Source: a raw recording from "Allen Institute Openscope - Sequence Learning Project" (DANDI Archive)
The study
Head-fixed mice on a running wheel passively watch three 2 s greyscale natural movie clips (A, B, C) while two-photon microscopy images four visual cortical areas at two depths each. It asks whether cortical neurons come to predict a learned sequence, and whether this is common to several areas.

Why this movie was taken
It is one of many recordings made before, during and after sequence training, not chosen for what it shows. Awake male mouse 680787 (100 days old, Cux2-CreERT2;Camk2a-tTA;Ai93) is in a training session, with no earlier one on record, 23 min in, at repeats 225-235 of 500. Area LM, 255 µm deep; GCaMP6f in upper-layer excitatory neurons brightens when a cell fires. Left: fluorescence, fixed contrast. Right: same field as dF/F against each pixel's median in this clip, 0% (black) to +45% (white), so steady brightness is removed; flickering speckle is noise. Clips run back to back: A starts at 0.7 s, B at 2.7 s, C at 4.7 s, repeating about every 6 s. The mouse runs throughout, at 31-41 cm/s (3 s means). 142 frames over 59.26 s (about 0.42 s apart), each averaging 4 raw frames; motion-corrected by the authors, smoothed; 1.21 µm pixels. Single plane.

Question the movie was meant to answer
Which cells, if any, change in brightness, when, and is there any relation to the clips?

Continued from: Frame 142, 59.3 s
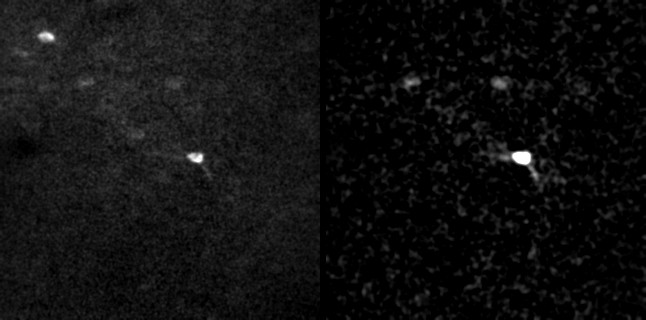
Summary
Upper-layer excitatory neurons in LM combine V1 drive with recurrent and feedback input; when they fire, calcium entry brightens GCaMP6f. Over 59 s this population fired sparsely, mostly as bursts fading within about a second.

The late-C neuron, left of and slightly below centre, fired in every C, starting about 1.4-1.8 s into the clip: strongly around 0.4, 6.3, 12.6, 18.5, 24.4, 42.4 and 54.6 s, weakly at 30.3, 36.6 and 48.3 s. The brightest soma's raw fluorescence rose as C opened in nine of ten passes (missing only 46.8 s). Early episodes lasted well into A or B, with extra bursts such as 8.0 and 12.6 s; late ones (53.0 and 58.8 s) were small and barely showed in dF/F, because its long active spells set a high median.

The lower-left neuron fired in late A at 2.5 and 8.4 s but did not keep that timing. Neurons fired together at 33.6 s and 46.7-47.1 s, and one just right of centre burst at 37.8 and 59.3 s, in different clips.

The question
Yes for two cells. The late-C neuron burst in ten of ten C clips, always beginning before A, with a size that varied several-fold. The brightest soma rose within about half a second of nine of ten C onsets, but at only one of ten A onsets (a burst that began before A) and one of ten B onsets; compare 28.6 with 29.0 s, and 52.5 with 53.0 s. Steady timing with variable gain is also known for V1 responses to repeated movies [PMC8397750]. Weaker candidates are a cell left of and slightly above centre in late B (34.0, 39.9 and 46.2 s) and a lower-right cell in early B (39.1, 45.0 and 57.2 s), each in three of ten passes. Other activity is unrepeated or inconsistent. Because clip order never changes, visual drive and anticipation cannot be separated, and learning cannot be judged.

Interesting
1. The brightest soma's C responses shortened and shrank but did not disappear. This could be adaptation to repetition, or a change in arousal or attention; sustained running makes simple stopping an unlikely cause. In the same field a day later, with the mouse still, the matching soma again rose clearly at seven of ten C onsets, so the response was not permanently lost. In a random-order session two days after that it showed no distinct C-onset rise, but a bright neighbour overlapped it and C never followed B in that clip. Follow the cell over all 500 repeats with pupil size and eye position, then present C after A, B and grey at matched running.

2. The same soma has high resting fluorescence, yet fires strongly and returns to baseline. It may hold more indicator or resting calcium, which could distort its responses. I am confident it is active, unsure why it is bright. Targeted patch recording or a second, calcium-independent fluorophore could distinguish these, and histology could check for nuclear filling.

3. Neurons sometimes fire together (33.6 s; 46.7-47.1 s, when dF/F also rose around them). They may share input or form a recurrent ensemble. Diffuse rises come without sideways image movement, which favours neuropil activity, but a small change in depth cannot be excluded. Confidence is low: few events. Test whether pairs co-fire beyond their clip-locked rates during a grey screen, with motion correction in depth, then stimulate one cell optically.

